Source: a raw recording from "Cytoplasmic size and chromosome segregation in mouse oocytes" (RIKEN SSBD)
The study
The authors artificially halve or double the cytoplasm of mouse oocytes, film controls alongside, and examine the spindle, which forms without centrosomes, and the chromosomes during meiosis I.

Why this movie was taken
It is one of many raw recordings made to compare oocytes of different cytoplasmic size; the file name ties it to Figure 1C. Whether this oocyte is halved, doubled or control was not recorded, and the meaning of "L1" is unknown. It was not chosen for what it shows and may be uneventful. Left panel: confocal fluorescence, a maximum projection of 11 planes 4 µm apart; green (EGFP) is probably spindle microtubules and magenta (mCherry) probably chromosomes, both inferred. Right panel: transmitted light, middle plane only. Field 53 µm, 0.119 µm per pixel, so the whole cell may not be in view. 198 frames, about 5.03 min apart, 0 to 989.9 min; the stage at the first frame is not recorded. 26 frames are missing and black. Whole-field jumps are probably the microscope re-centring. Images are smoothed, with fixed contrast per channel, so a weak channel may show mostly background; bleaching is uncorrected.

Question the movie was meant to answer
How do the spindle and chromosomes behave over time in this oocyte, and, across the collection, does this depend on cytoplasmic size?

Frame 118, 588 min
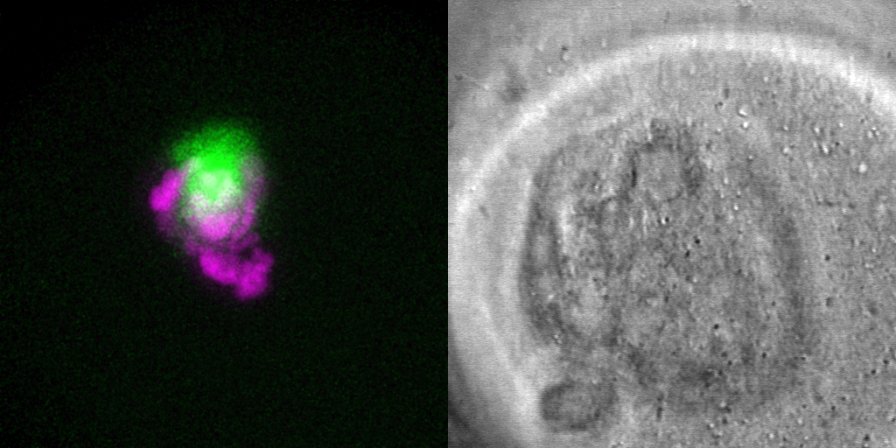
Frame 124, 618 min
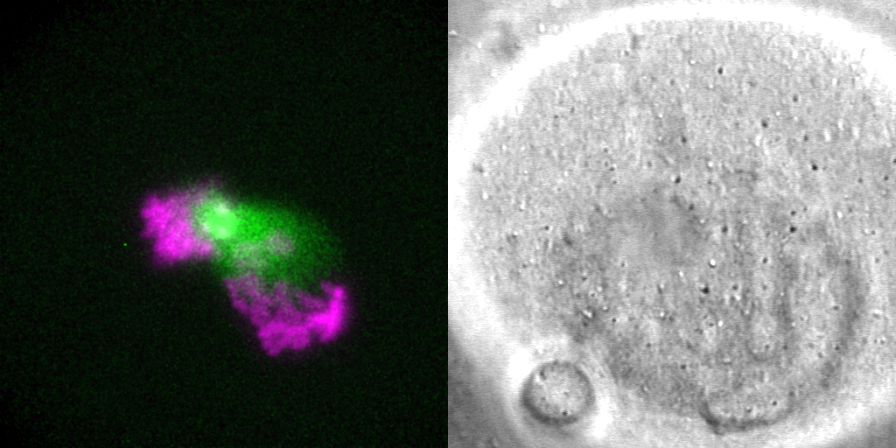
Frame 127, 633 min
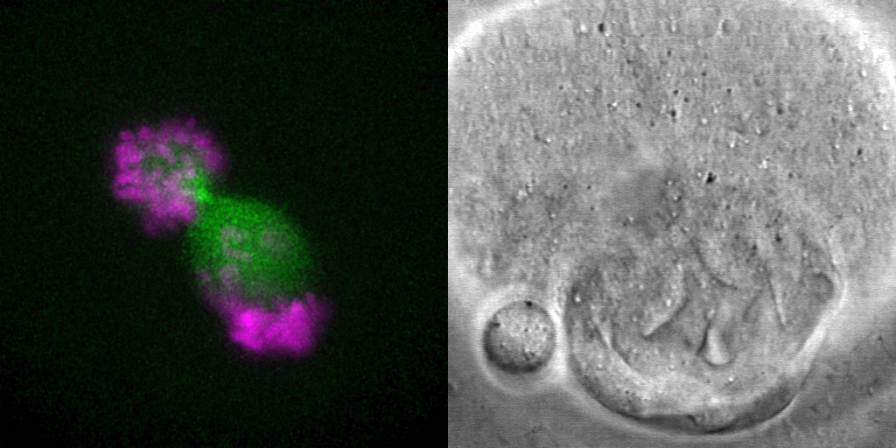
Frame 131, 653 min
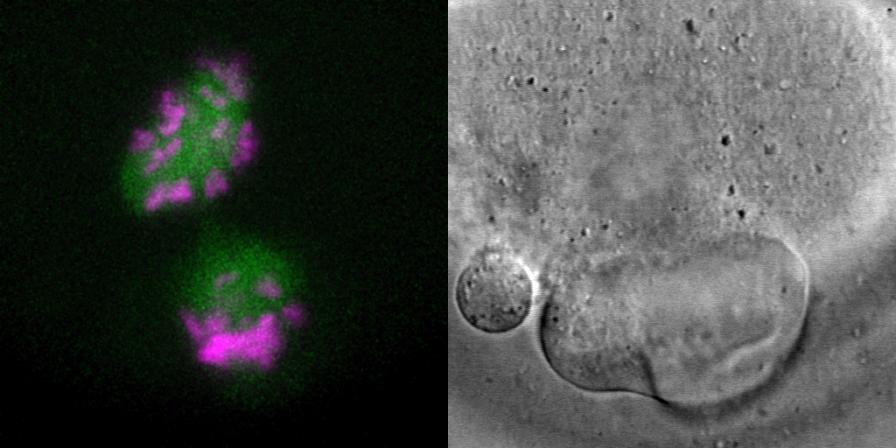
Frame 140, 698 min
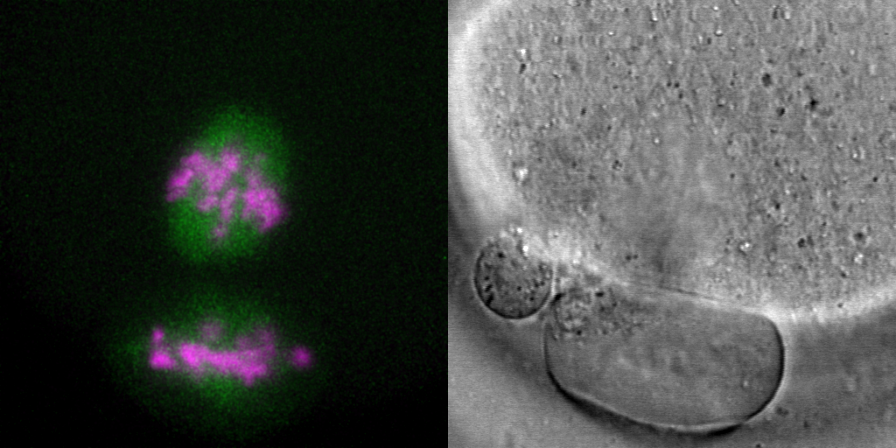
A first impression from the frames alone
At least three chromosome bodies lie inside the polar body's half of the central spindle. Frames: small bodies overlie the microtubule dome at 618-653 min, separate from the clump at its far edge, and by 678 min a few sit just above a flattened bar. One more body stays to the side. Inference: they may be late-segregating homologues that reached the polar side, or dyads pulled out of the clump by a new polar body array. The first implies an error-prone anaphase, the second active microtubules in a cell usually treated as inert. Overlap in depth is possible.

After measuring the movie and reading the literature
Stray chromosomes move towards their polar-body group
After the first division of one mouse egg cell, at least four chromosome bodies in its small polar body lay between the main chromosome clump and the bridge to the egg, and most then moved away from the bridge until they lay beside the clump as it flattened into a plate; whether they were scattered from that clump or left behind in the division could not be settled.

What cannot be tested comes first. The origin of the bodies depends on single planes between 573 and 603 min. Only maximum projections of planes 4 µm apart exist, two of those frames are black, and the sets overlap there.

After the first meiotic division a mouse oocyte goes straight into a second spindle. In this oocyte, from frame 123 (about 613 min), at least three and in frame 127 at least four chromosome bodies lie between the bridge and the polar body's main clump. Up to 27% of polar-body red lies more than 5 µm bridge-ward of the clump, falling to 14% by frame 130. The same measure gives 0.5-4% in three comparison oocytes from two movies, so this is 1 of 4 oocytes.

The bodies move away from the bridge: the one nearest the neck goes from 4.3 to 7.7 µm, a second from 5.7 to 11.4 µm, in frames 123-130. Their gap to the clump does not fall steadily. It widens to 11.7 µm for the first body at frame 127 and then falls to 9.2; the neck-to-clump length also grows from 14 to 17 µm before levelling. Later two bodies lie 3-6 µm from the clump centre, beside a flattening plate of about 15 x 3.3 µm, and one side body never joins.

Were they left behind in anaphase? At 563-568 min the space between the sets is empty, where an injected body is detected, and the polar-body set holds 46-50% of red. At 568 min it looks like a cup facing the bridge. Threads trail later, as the polar body swells and folds. I favour scattering of an already segregated set, at 45%. Against this, the bodies are closest to the neck when first resolved, and a receding clump could have left slow chromosomes; late segregation keeps 20%.

Early prometaphase II in the polar body has 25%. Two other polar bodies in the dataset have chromosomes spread over microtubules, and the egg set starts to open only 10-15 min after the bodies appear. In the egg, such movement before congression is known (PMC6680117); what is left as new is one polar body doing something similar with its bridge intact.

Projection did not create the bodies, but a tilted cup may exaggerate their spread before frame 127, and it hides whether they lie inside or on the microtubule dome. No cause was measured. The paper's full text was not available. I score this as modest.

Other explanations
1. Early prometaphase II: polar-body microtubules move chromosomes out, then congress them, about 25%. For: other polar bodies spread chromosomes; a plate forms; the egg set is tightest at frame 124 (rms 3.39 µm) and opens from 125-126 (3.77, 4.10) to 131 (5.87), so the bodies at 122-123 lead it by only about 10-15 min, not the 20 min I first gave. Against: the bridge is intact, and three comparison oocytes keep a clear dome with the bridge present.

2. Late-segregating homologues, about 20%. For: bodies near the neck when first resolved, low lobe share at 118-122, gaps widening to 127. Against: clear gap at 563-568 min with a positive control. Chromosomes hidden against a clump, or crossing after 568 min, are not excluded.

3. Projection of a tilted cup or ring, about 10%. For: cup shape at 114, bodies at different focus, apparent length changes 14-17 µm in 123-130. Against: in 127-130 bodies advance from the neck by 2 µm or more while neck-to-clump changes little. A rotation changing the bodies' depth relative to the clump could still mimic part of this.

4. Noise or display: rejected; distinct consecutive frames with strong contrast.

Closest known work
PMC6680117 (opened as passages) is the nearest. Same: live imaging from anaphase I to metaphase II in mouse oocytes; after interkinesis chromosomes individualise, most move 6-7 µm and a few up to 15 µm from the centre, then congress. Its times (40, 40 and 70 min) roughly fit this oocyte. Differs: it tracks the secondary oocyte and calls the polar body 'deteriorating'. Left as new: one polar body showing displaced chromosomes approaching a plate, starting with the bridge intact.

PMC7253481 (opened as passages): fast bipolar spindle reformation after anaphase I, with microtubule and chromosome markers. Differs: passages read concern the oocyte.

PMC3220673 (abstract opening only): checkpoint and meiosis I segregation errors in mouse oocytes; not polar-body arrangement.

Other searches gave nothing closer in titles or abstract openings; the index is limited.

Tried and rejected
Automatic neck profile at 113, 114 and 116: dome length zero, values discarded; replaced by a gap test with an injected control, uninformative at 116 because the sets overlap. Green dip as a test of 'inside': inconclusive. Chromosome counts of 20 per set: not possible in projections. My first reading that gaps shrink throughout and that the egg opens 20 min later was corrected by a check: gaps widen until 127 and the lead is about 10-15 min. Egg size in projection is itself tilt-dependent (3.75-4.10 µm at 113-114).

